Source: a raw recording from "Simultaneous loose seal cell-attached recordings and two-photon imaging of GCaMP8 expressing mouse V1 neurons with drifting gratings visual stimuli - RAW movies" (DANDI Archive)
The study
The authors test jGCaMP8 calcium sensors, delivered by AAV (synapsin promoter), in layer 2/3 of mouse primary visual cortex. They image cell bodies and neuropil while a loose-seal pipette records action potentials from one neuron, to ask how quickly and reliably fluorescence reports spikes.

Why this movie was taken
It is one of many such recordings across sensors and cells, not selected for its content. The mouse (478342, male) is lightly anaesthetized; depth about 106 µm; sensor jGCaMP8f, brighter when calcium rises. The recorded cell, a putative pyramidal neuron, lies about 32% from the left and 56% from the top of each panel. Top panel: fluorescence, fixed contrast. Bottom: dF/F in the same field against each pixel's 25th percentile, black -11.9% to white +55.7%. Pixels 0.42 µm. The clip covers 0-32.8 s in 201 frames, each averaging 20 raw frames acquired at 122 Hz (about 0.16 s), so faster changes are blurred. Smoothed; alternate scan lines realigned; no motion or bleaching correction. Full-field gratings (0.05 cycles/degree, 1 Hz) drift before the opposite eye: 180° at 1.8-3.8, 9.8-11.8, 13.8-15.8, 21.8-23.8 and 29.8-31.8 s; 360° at 5.8-7.8 and 25.8-27.8 s; 270° at 17.8-19.8 s.

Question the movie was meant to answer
Does fluorescence change in the recorded neuron, other cells or neuropil, when and where, and how does any change relate to the gratings and to recorded spikes?

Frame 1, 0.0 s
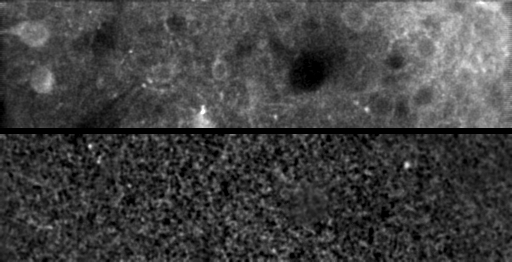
Layer 2/3 of visual cortex is near rest here, before the first grating at 1.8 s. Pyramidal cells and interneurons are embedded in neuropil, a felt of dendrites, axons and synapses. When a neuron spikes, voltage-gated channels admit calcium; jGCaMP8f binds it and brightens within milliseconds, then dims as calcium is pumped out and buffered. The neuropil instead pools input from many local and distant axons and dendrites.

The recorded neuron appears as a faint ring because the sensor fills its cytoplasm but is largely kept out of the nucleus; other somata share this form. Two cells near the left edge look more filled, possibly from heavier expression or sensor entering the nucleus. The large dark oval is probably a blood vessel. The dark diagonal band that narrows to a tip at the recorded cell is almost certainly the loose-seal pipette, since other recordings of this dataset show the same band ending on their recorded cells.

In dF/F, neither the recorded soma nor any other stands out from grainy noise, and the neuropil shows no coordinated rise. The pipette registers no action potential at this point, so the recorded cell really is silent. A few small puncta exceed baseline, perhaps active boutons or dendritic segments, though one frame cannot exclude noise. The gratings will test whether drive from the eye raises calcium in this cell, its neighbours or the neuropil.

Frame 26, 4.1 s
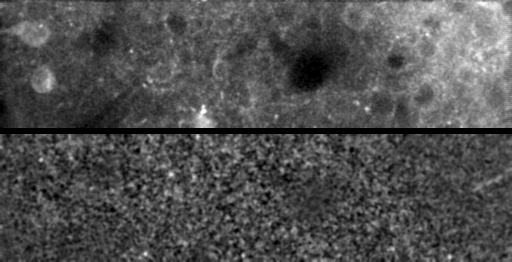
During the first grating, calcium rose strongly in a few small processes, while the recorded soma showed no clear response and the pipette logged no action potential. One punctum near the recorded cell began to brighten at 2.8 s, peaked near 3.1 s at roughly twice its resting fluorescence and was weaker by 3.4 s. A compact cluster beside the vessel brightened at 3.1-3.6 s and had gone by 4.1 s. These are probably axonal boutons or short dendritic stretches whose calcium rises with spikes or synaptic input and is then cleared.

Just after the grating, a thin straight process at the far right stands out, probably a stretch of dendrite or axon. Neuropil dF/F is also up by about 5% at 4.1 s. The cells keep their places and their sharpness, so pooled activity is a better explanation than a focal shift.

One trial cannot show that the grating drove these events. At the punctum's site there was only a single weak flicker at 0.7 s, barely above noise, so before the grating it was nearly quiet.

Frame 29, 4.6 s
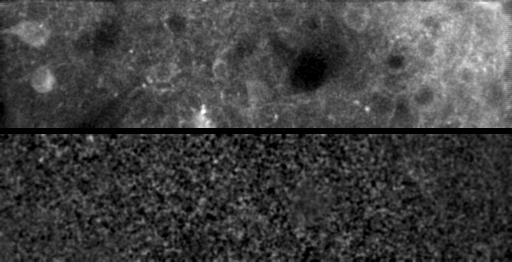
About half a second after the grating the neuropil peaks briefly and then settles back to baseline. Its dF/F reaches about 7% across the field at 4.3 s and is gone by 4.6 s, as expected if many axons and dendrites were active together for a moment, spontaneously or as the stimulus ended. The straight process at the far right, bright at 4.1 s, is lost by 4.3 s, which suits brief calcium entry followed by rapid clearance.

A rounded patch to the right of the vessel, over a ring-shaped soma, rises about 6% above its surroundings at 4.3-4.4 s and fades. It may be a neighbouring neuron that fired briefly without a grating on screen, but it is weak.

The recorded soma shows no rise beyond the neuropil around it, and the pipette logged no action potential. The neighbouring cells keep the same outlines and sharpness as the neuropil rises and falls, so pooled calcium is the likelier cause, although a small movement in depth cannot be wholly excluded.

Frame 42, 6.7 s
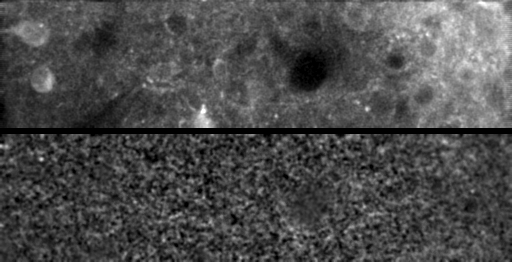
The second grating (360°, from 5.8 s) coincides with a late, modest rise in the neuropil. From 4.6 s to 6.4 s it stays near baseline, then by 6.7 s dF/F is up by about 4%, most clearly at the right and below the vessel. At the far right a ring-shaped soma remains a dark spot within the raised signal, as expected if axons and dendrites gain calcium while that cell stays quiet. Visual drive is plausible, but a rise starting nearly a second after onset could equally be spontaneous. The neighbouring somata keep their outlines, so a focal shift is not needed to explain it.

A group of puncta near the small dark profile right of the vessel brightens at 6.1 s, perhaps boutons, though its dF/F is weak. The punctum on the upper-left cell is already bright at 4.9 s and reappears through 6.7 s, so this grating did not start it.

The recorded soma does not yet exceed its surroundings, and the pipette has logged no action potential so far.

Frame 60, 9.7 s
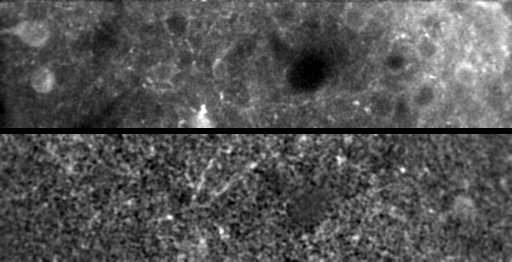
The recorded neuron fires, and its calcium follows. The pipette logged four action potentials between 6.9 and 7.6 s; from about 7.0 s the whole soma brightens in dF/F, peaking near 14% against about 6% in the neuropil around it, and it stays raised to about 8 s. The surrounding neuropil sinks at 7.2-7.5 s while the soma stays up, so the signal belongs to the cell. This small, prolonged rise is what a few spikes spread over 0.7 s should give with so fast a sensor. It falls in the last second of the 360° grating, so visual drive is possible, but one trial cannot show it.

The ring-shaped soma at the far right behaves differently: its dF/F rises from about 8.5 s and grows to 9.7 s with no grating on, which suggests repeated spikes. A punctum at the edge of the dark patch near the upper-left cell flares at 8.2-8.7 s, also without a stimulus.

At 9.7 s two straight, beaded processes, probably dendrites, fan out between the recorded cell and the vessel, and puncta brighten below the recorded soma. Most of this frame precedes the grating starting at 9.8 s, so spontaneous calcium entry is likely.

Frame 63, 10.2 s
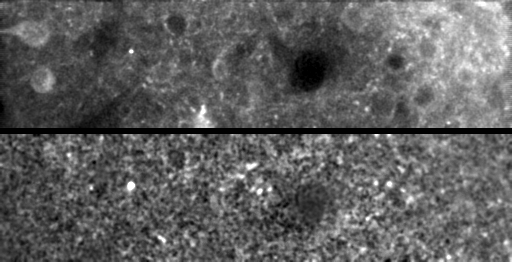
The third grating begins at 9.8 s, and within 0.4 s calcium rises both in the pooled neuropil and in scattered small compartments. Neuropil dF/F, about 8% just before, jumps to about 14% across the whole field by 10.2 s, the largest rise so far, while the vessel lumen stays dark. Visually driven axons and dendrites fit this well, although the neuropil had already begun to climb at 9.5-9.7 s, so ongoing activity contributes. The recorded soma rises little beyond its surroundings, and the pipette logged no spike.

A punctum on the vessel-free side of the recorded cell, faint at 10.0 s, is more than twice its resting brightness at 10.2 s. It sits where the punctum of the first 180° trial flared. A cluster beside the vessel also brightens where one did in that trial, and others light around the small dark profile, probably boutons or dendritic segments.

The two thin processes fade at 9.8 s, then short segments along the path of one brighten again, which favours repeated calcium entry and clearance. The far-right soma, strongest at 9.8 s, dims over the same time as calcium clears.

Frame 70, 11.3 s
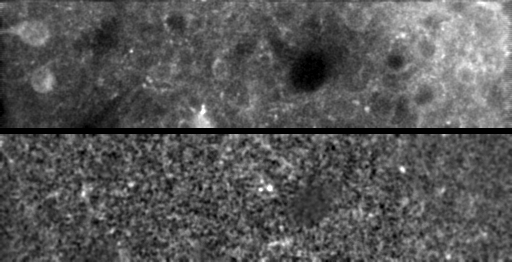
Partway through the third grating the neuropil stays strongly raised and only slowly declines, while small compartments rise and fall on different schedules. Neuropil dF/F is about 13-14% at 10.2-10.5 s, still about 11% at 11.0 s and 9% at 11.3 s, which suits sustained pooled drive that adapts. The recorded soma follows its surroundings and adds little of its own; the pipette logged no spike.

The bright punctum near the recorded cell weakens by 10.7 s, recovers at 11.0-11.2 s and fades by 11.3 s, peaks about 0.8 s apart. Inputs following the 1 Hz drift could do this. The compact cluster beside the vessel instead stays raised from 10.2 s to 11.3 s, so it follows the grating without clear cycles.

A beaded chain on the vessel's far side lights up at 10.3-10.5 s and is gone by 10.8 s. A short process below the vessel stays raised from 10.8 s to 11.3 s. A thin beaded process between the two left-edge cells lights up along its length at 11.0-11.2 s and has faded by 11.3 s, as a passing axon or dendrite would after a brief discharge. These probably belong to different neurons.

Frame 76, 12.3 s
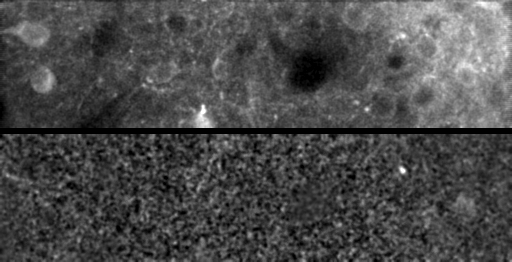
As the third grating ends at 11.8 s, calcium clears from the neuropil and several small compartments while a neighbouring soma becomes active. Neuropil dF/F falls from about 9% at 11.3 s to 5% at offset and 3% by 12.3 s, beginning its decline well before the stimulus ends, so adaptation as well as loss of drive is likely. The paired puncta beside the vessel stay bright from 11.3 to 11.6 s, dim by 11.8 s and are lost in noise by 12.1 s, and the short process below them fades too. A punctum near the small dark profile stays bright to 12.3 s, so it does not follow the grating.

The far-right soma brightens at 11.8 s, dips at 12.0 s and peaks at 12.1 s, about 16% above its surroundings, with a tapered extension, perhaps a proximal dendrite, then dims. Nearby outlines hold steady, which favours two brief spike bursts and strengthens the earlier spiking interpretation. It is again active largely outside a grating.

The recorded soma shows no distinct rise, and the pipette logged no action potential.

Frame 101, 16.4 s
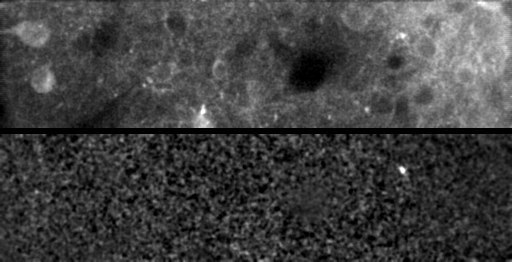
During the fourth grating (13.8-15.8 s, again 180°), the same small compartments that lit in earlier 180° trials rise again, while the recorded soma shows no distinct rise and the pipette logs no spike. The punctum near the recorded cell rises by about half at 14.1 s, 0.3 s after onset, with a weak return at 15.1 s. The paired puncta between the recorded cell and the vessel are bright from 14.3 to 14.8 s, starting about 0.4 s after onset as they did in the third trial, and sink to a trace by 15.1 s with the grating still on. Repetition at the same sites and delay makes visually driven boutons or dendritic segments likely.

Before the grating, the far-right soma stays active, 11-14% above its surroundings at 12.5-13.1 s, then falls quiet by 13.6 s and does not recover, so its activity does not follow this grating. The punctum near the small dark profile stays bright throughout, independent of the stimulus.

Neuropil dF/F rises to about 7% at 14.1-14.6 s, then drops to baseline by 14.9 s and stays there to 16.4 s, a transient onset response or a spontaneous wave. Cell outlines hold steady across the drop.

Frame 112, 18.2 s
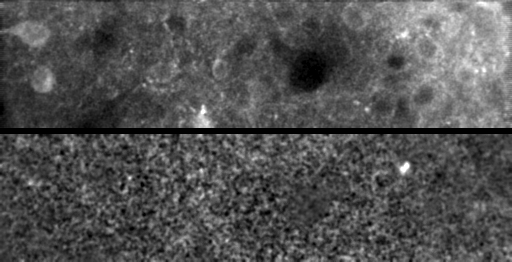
Soon after the fifth grating starts at 17.8 s, the first to drift at 270°, calcium rises in the neuropil on both sides of the vessel. At 17.9 s dF/F is at baseline; by 18.2 s it is up by about 7%, including below the recorded cell. The vessel lumen gains only about a tenth as much signal as the neuropil, arguing against stray screen light. Visually driven axons and dendrites fit this well, because the rise begins within 0.2-0.4 s of onset and the pipette and cell outlines look unchanged. In other lightly anaesthetized mice, layer 2/3 neuropil responds to gratings more reliably than neighbouring somata (PMC5519560). The recorded soma does not exceed its surroundings, and the pipette logged no spike.

Earlier events occurred without a stimulus. At 17.4 s a punctum between the recorded cell and the neighbouring ring-shaped soma flares, then fades at 17.5 s and is gone by 17.9 s, consistent with brief calcium entry and clearance. The far-right soma also rises weakly at 17.4 s, again outside a grating. The punctum near the small dark profile stays bright and gains a second lobe by 17.9 s, perhaps an adjacent bouton.

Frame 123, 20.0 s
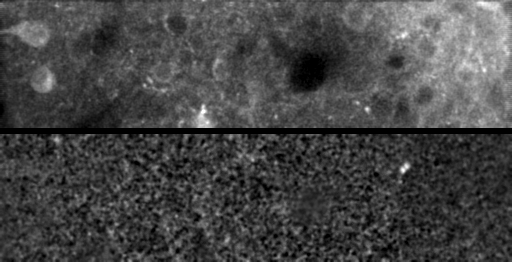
While the 270° grating drifts, pooled neuropil calcium stays raised almost to its end, the clearest stimulus-matched neuropil response so far. Neuropil dF/F is about 7-9% from 18.2 to 19.2 s and 5% at offset (19.8 s), and is back at baseline by 20.0 s. The recorded soma rises only with its surroundings, and the pipette logged no spike.

Several thin processes and puncta, probably axons or dendrites, brighten as well. A far-right punctum flares at 18.5 s and again, more weakly, at 19.5 s. A short process between the recorded cell and the vessel is bright at 18.5-18.9 s, weaker at 19.4 s, returns at 19.7 s and is lost by 20.0 s. Spacings of about a second suit input following the 1 Hz drift, though two peaks each cannot exclude spontaneous firing. By contrast, the punctum near the recorded cell that flared in 180° trials stays silent, so it may be selective for direction.

Other segments near the recorded cell brighten together at 18.9 s, and the punctum near the small dark profile gains a long tail, so it probably belongs to a longer neurite.

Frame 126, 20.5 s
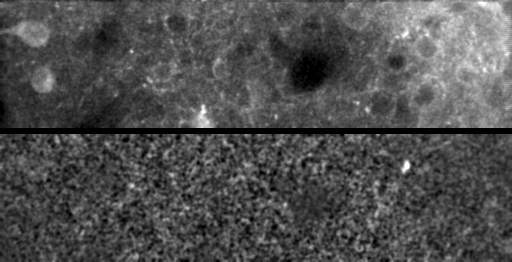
A neighbouring neuron, the upper-left cell, very probably fires just after the 270° grating ends at 19.8 s. Its calcium is at baseline at 20.0 s, jumps by about 24% at 20.2 s through the cell body and into tapered processes on opposite sides, is less than half that at 20.3 s and almost lost by 20.5 s. Action potentials opening calcium channels across the soma and proximal dendrites, followed by rapid clearance, fit this well. The rise is strongest in a rim around a dimmer centre, as expected if cytoplasmic calcium leads and nuclear calcium changes less. Its size cannot separate one spike from a short burst, and one event about 0.4 s after offset could be an off response or spontaneous.

The lower-left cell and the recorded soma show no matching rise, so movement cannot explain it, and the pipette logged no spike in the recorded cell. By 20.5 s neuropil dF/F is up by about 6% on both sides of the vessel with no grating on, a spontaneous or delayed off response of pooled activity. The punctum near the recorded cell flickers then too, weakly, so it is not silent without a stimulus. The punctum near the small dark profile stays bright.

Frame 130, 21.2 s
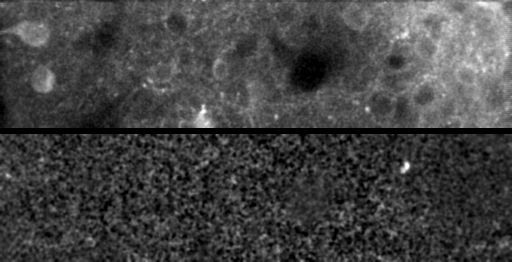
In the gap between gratings, the tissue falls back toward rest, with only brief calcium rises in a few small compartments. A short process on the far side of the vessel from the recorded cell flares at 20.7 s and is nearly gone by 20.8 s. A punctum below the vessel then peaks at 20.8 s and is back near baseline by 21.0 s. That punctum is visible before and after its flare without moving, which favours fast calcium entry and clearance, probably in a bouton or short dendritic stretch. No grating is on, so these events are probably spontaneous.

The upper-left cell does not fire again, and the recorded soma shows no distinct rise; the pipette logged no spike. Neuropil dF/F falls from about 6% at 20.5 s to baseline by 21.2 s. The vessel lumen hardly changes and nearby somata keep their sharpness, so pooled activity has probably subsided. The punctum near the small dark profile stays bright, independent of this quiet period.

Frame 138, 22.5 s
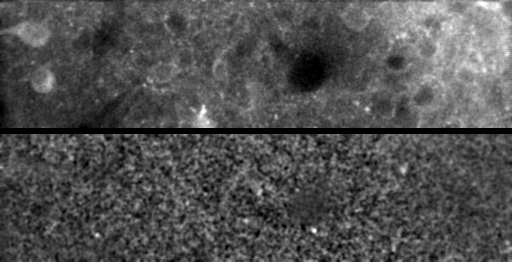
The sixth grating (180°, from 21.8 s) coincides with rising calcium in small processes and then in the neuropil. Both are near baseline at 21.8 s. The punctum near the recorded cell brightens at 22.1 s, about 0.3 s after onset as in earlier 180° trials, though weakly. By 22.3 s a pair of puncta between the recorded cell and the vessel brightens, then weakens as another flares just below the vessel at 22.5 s. The same pair flared in all three earlier 180° trials, so visually driven boutons or dendritic segments are now the better explanation.

By 22.5 s neuropil dF/F is up by about 6% on both sides while the vessel lumen stays dark and cell outlines hold steady, so pooled drive is likely.

A ring-shaped soma at the upper far right, not the one active earlier, rises faintly at 22.0-22.1 s and is lost by 22.3 s, perhaps a brief discharge. The recorded soma shows no distinct rise, and the pipette logged no spike.

The long-bright punctum near the small dark profile begins to dim from 22.3 s, through calcium clearance or loss of focus; its timing alone does not show suppression by the grating.

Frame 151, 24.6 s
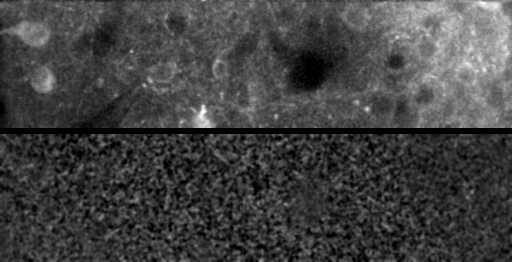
Calcium rises and clears in several processes and probably one neighbouring cell during the rest of the 180° grating, and the neuropil peaks just after it ends at 23.8 s. A rounded patch about 10 µm across, at the vessel edge away from the recorded cell, jumps by about 23% at 23.0 s and fades over the next two frames. It is probably a neuron partly hidden beside the vessel that fired briefly, the clearest somatic event within a grating so far.

The punctum near the recorded cell flares at 23.1 s, is lost at 23.6 s, returns at 23.8-23.9 s and fades by 24.3 s. With its rise at 22.1 s, these are three peaks 0.8-1 s apart, close to the 1 Hz drift. A short process near the upper-left cell flares at 23.5-23.6 s, and the cluster beside the vessel persists through 23.9 s; these are probably boutons or dendritic segments.

Neuropil dF/F reaches about 8% at 23.1 s, sinks, rises to 10% at 24.1 s while the vessel lumen stays dark, then returns to baseline by 24.6 s. An off response or spontaneous synchronous input is possible. Cell outlines hold steady during the drop. The recorded soma shows no distinct rise, and the pipette logged no spike.

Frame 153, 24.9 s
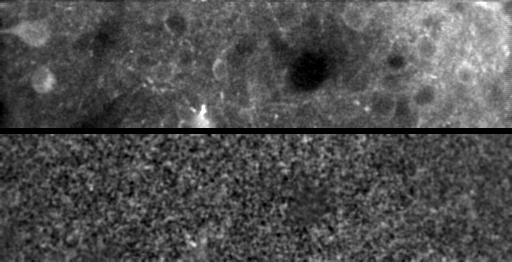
Between gratings, the far-right ring-shaped soma probably fires again: its dF/F rises about 8% above its surroundings, as a rounded patch matching the cell body, at 24.8 s and is mostly gone by 24.9 s. A small punctum beside it is already bright at 24.6 s, perhaps an adjoining process. Its outline is similar at 24.6 and 24.8 s, so a brief discharge with fast calcium clearance fits better than movement. This adds to its earlier activity outside gratings, about 1 s after the last one ended. A punctum beside the vessel also flares only at 24.8 s, probably a bouton or dendritic segment.

By 24.9 s neuropil dF/F has risen to about 5% while the vessel lumen stays dark, most likely spontaneous pooled input. The brightly filled structure below the recorded cell gains a side arm whose dF/F rises with the neuropil, as it also did at 24.1-24.3 s. Calcium in that arm is plausible, though a slight change in depth there cannot be excluded. The recorded soma shows no rise beyond its surroundings, and the pipette logged no spike in this interval.

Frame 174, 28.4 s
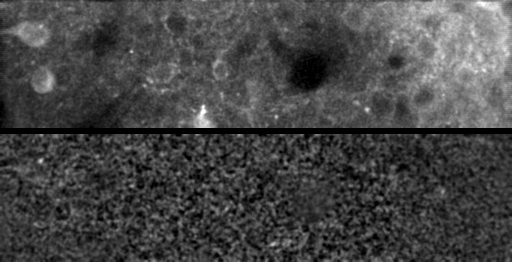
The recorded neuron fires again, between gratings. The pipette logged two action potentials at 25.3 s, and at 25.4 s the soma brightens to about 13% dF/F, clearly above the 6% around it, then falls back within one frame, as expected for a brief pair of spikes and rapid clearance. The neuropil is raised at the same time, about 8-9% at 25.1-25.4 s, so the cell may have joined a spontaneous wave of network input. The far-right soma is raised too, strongest at 25.7 s.

In the second 360° grating (25.8-27.8 s) the neuropil is low at 26.1-26.6 s, lifts to about 5% by 27.1 s and peaks near 9% at 27.9 s, when puncta between the recorded cell and the vessel and a curved process below the vessel also brighten. The recorded cell does not spike, unlike in the first 360° trial, so no consistent direction response is shown. A process between the two left-edge cells flares at 26.7 s.

After offset, a far-right punctum flares at 27.9-28.0 s, the upper-left cell rises weakly in a rim at 28.0 s, perhaps a small discharge, and the punctum near the recorded cell flares at 28.2 s without a stimulus. By 28.4 s the neuropil rise has collapsed.

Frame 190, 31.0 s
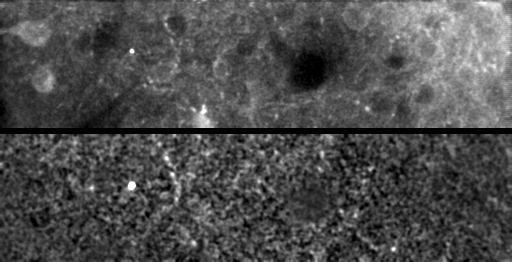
The last 180° grating (from 29.8 s) coincides with strong calcium rises in the same small compartments as before, the best evidence so far of visual drive. The punctum near the recorded cell nearly doubles at 30.2 s, is lost at 30.5 s and is brighter still at 31.0 s, about 0.4 and 1.2 s after onset. It has now flared in all five 180° trials, at these same delays in most of them, and in neither 360° trial nor the 270° one. A bouton or dendritic segment carrying direction-selective input tied to the 1 Hz drift fits well, although weaker flares at 20.5 and 28.2 s show it is not silent otherwise.

The cluster beside the vessel also returns and outlasts the punctum's dip. At 31.0 s a beaded process lights up along the recorded cell's flank, probably a passing axon or a thin dendrite; parts of it were visible earlier, which favours calcium entry.

The pipette logged one action potential at 30.1 s, but the recorded soma shows no rise clear of noise, so a single spike goes unresolved here. Before onset, several puncta and a short process near the lower-left cell flared at 28.7-28.9 s, probably spontaneously. Neuropil dF/F is at baseline at 30.5 s and about 4% at 31.0 s.

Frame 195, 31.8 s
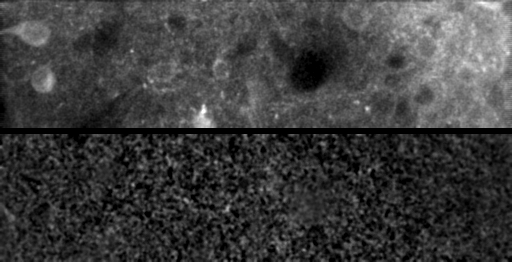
Calcium clears from the active processes before the last grating ends at 31.8 s, each on its own schedule. The beaded process along the recorded cell's flank is already patchy at 31.2 s and almost lost by 31.5 s, as expected for a brief discharge in an axon or thin dendrite. The punctum nearby stays more than twice its resting brightness to 31.3 s, then declines through 31.5 s to a trace at 31.7 s. It keeps its position as it dims, which favours calcium removal over drift. For so fast a sensor the plateau and decline are slow, so continued spikes or prolonged calcium entry probably contribute. That would suit a phase of the 1 Hz drift.

A short process by the upper-left cell flares at 31.2 s, as it did late in other 180° trials, and paired puncta beside the vessel flare at 31.5 s, probably different neurites.

Neuropil dF/F falls from about 4% at 31.3 s to below baseline by 31.8 s; the fall begins before offset, so it cannot be attributed to it. The recorded soma shows no distinct rise, and the pipette logged no spike.

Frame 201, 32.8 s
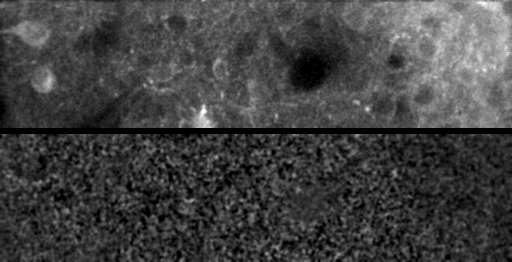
The tissue is close to rest in the second after the last grating, and no cell body shows a convincing discharge. A punctum beside the upper-left cell flares at 32.0 s and is nearly gone within a frame or two. This is probably brief calcium entry and clearance in a bouton or dendritic segment, but one event 0.2 s after offset cannot separate an off response from spontaneous firing. Neuropil dF/F stays at or just below baseline, so there is no sustained off response.

At 32.8 s a short segment beside the recorded soma brightens faintly. In this last frame the pipette's edge and the upper-left cell both lose a little contrast, so a slight shift in depth may contribute.

The recorded soma is quiet here, and the pipette logged no spike. Over the movie it brightened with four spikes at 6.9-7.6 s and with two at 25.3 s, but not detectably with one at 30.1 s. In GCaMP6 mice, too, many single spikes are missed under population-imaging conditions (PMC8060029). The strongest activity was in small processes, some of them repeatedly driven by 180° gratings, with pooled neuropil rises and a few neighbouring somata on less consistent schedules.

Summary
In this patch of layer 2/3, spikes and synaptic input let calcium into neurons. jGCaMP8f brightens as it binds that calcium, then dims as the cell clears it. Near rest at 0.0 s, the tissue later showed its strongest calcium rises in small compartments, probably boutons, axons and thin dendrites. Some recurred with 180° gratings (3.1, 10.2, 14.4, 23.1, 31.0 s); others flared without a stimulus (8.4, 17.4, 20.7, 28.7 s).

The recorded soma brightened modestly with its own spikes, at 7.0-8.0 s and 25.4 s. Neighbouring somata also became active: the far-right cell at 8.5-10.2 s, 11.8-13.1 s and 24.8-25.9 s, the upper-left cell at 20.2 s, and a probable soma at the vessel edge at 23.0 s. Neuropil dF/F rose across the field to about 14% at 10.2-10.5 s, 9% at 18.7 s, 10% at 24.1 s and 9% at 27.9 s, returning to baseline between (16.4, 20.0, 24.6, 28.4 s). Cells held their place to within about 0.2 µm, so most of this is calcium rather than movement; slight shifts in depth cannot be fully excluded.

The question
Yes, fluorescence changes in all three. The recorded soma rose to about 14% with four spikes (6.9-7.6 s) and 13% with two spikes (25.3 s), each clear of the surrounding neuropil, but one spike at 30.1 s gave no resolvable signal. Those spikes do not follow the gratings consistently: four came late in the first 360° trial, none in the second, two between gratings and one early in the last 180° trial.

Small processes give the best visual responses. A punctum near the recorded cell and a cluster beside the vessel rose in all five 180° trials; the punctum stayed silent in both 360° trials and the 270° trial, and the cluster responded more weakly to 360°. Neuropil rose within 0.4 s of the 9.8 and 17.8 s onsets and fell to baseline just after the 270° grating ended, but elsewhere it peaked after offset (4.3, 24.1, 27.9 s) or collapsed mid-grating (14.9 s), so spontaneous network activity is mixed in. Neighbouring somata fired largely outside gratings, except the vessel-edge event at 23.0 s.

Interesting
1. The punctum near the recorded cell responded only to 180° gratings, usually about 0.3-0.4 and 1.2-1.4 s after onset, as a direction-selective bouton or dendritic segment following the 1 Hz drift would. Confidence in visual drive is fairly high, since it recurred in five of five trials; direction tuning rests on three other trials, and it flared without a grating at 20.5 and 28.2 s. More directions and a varied temporal frequency would test this.

2. The far-right soma was active mostly between gratings, and its signal fell soon after the 9.8 and 25.8 s onsets. It might be suppressed by these stimuli, prefer others, or follow arousal. I am fairly confident that it fired, but not that gratings suppress it. Broader stimuli with pupil or EEG monitoring would help.

3. A punctum near the small dark profile, bright from about 9 to 22 s with some fluctuation, gained a tail at 18.9 s and dimmed from 22.3 s. Sustained calcium in one neurite is possible, but a slow local change in depth is not excluded. Volumetric imaging with a calcium-independent red marker would separate them.

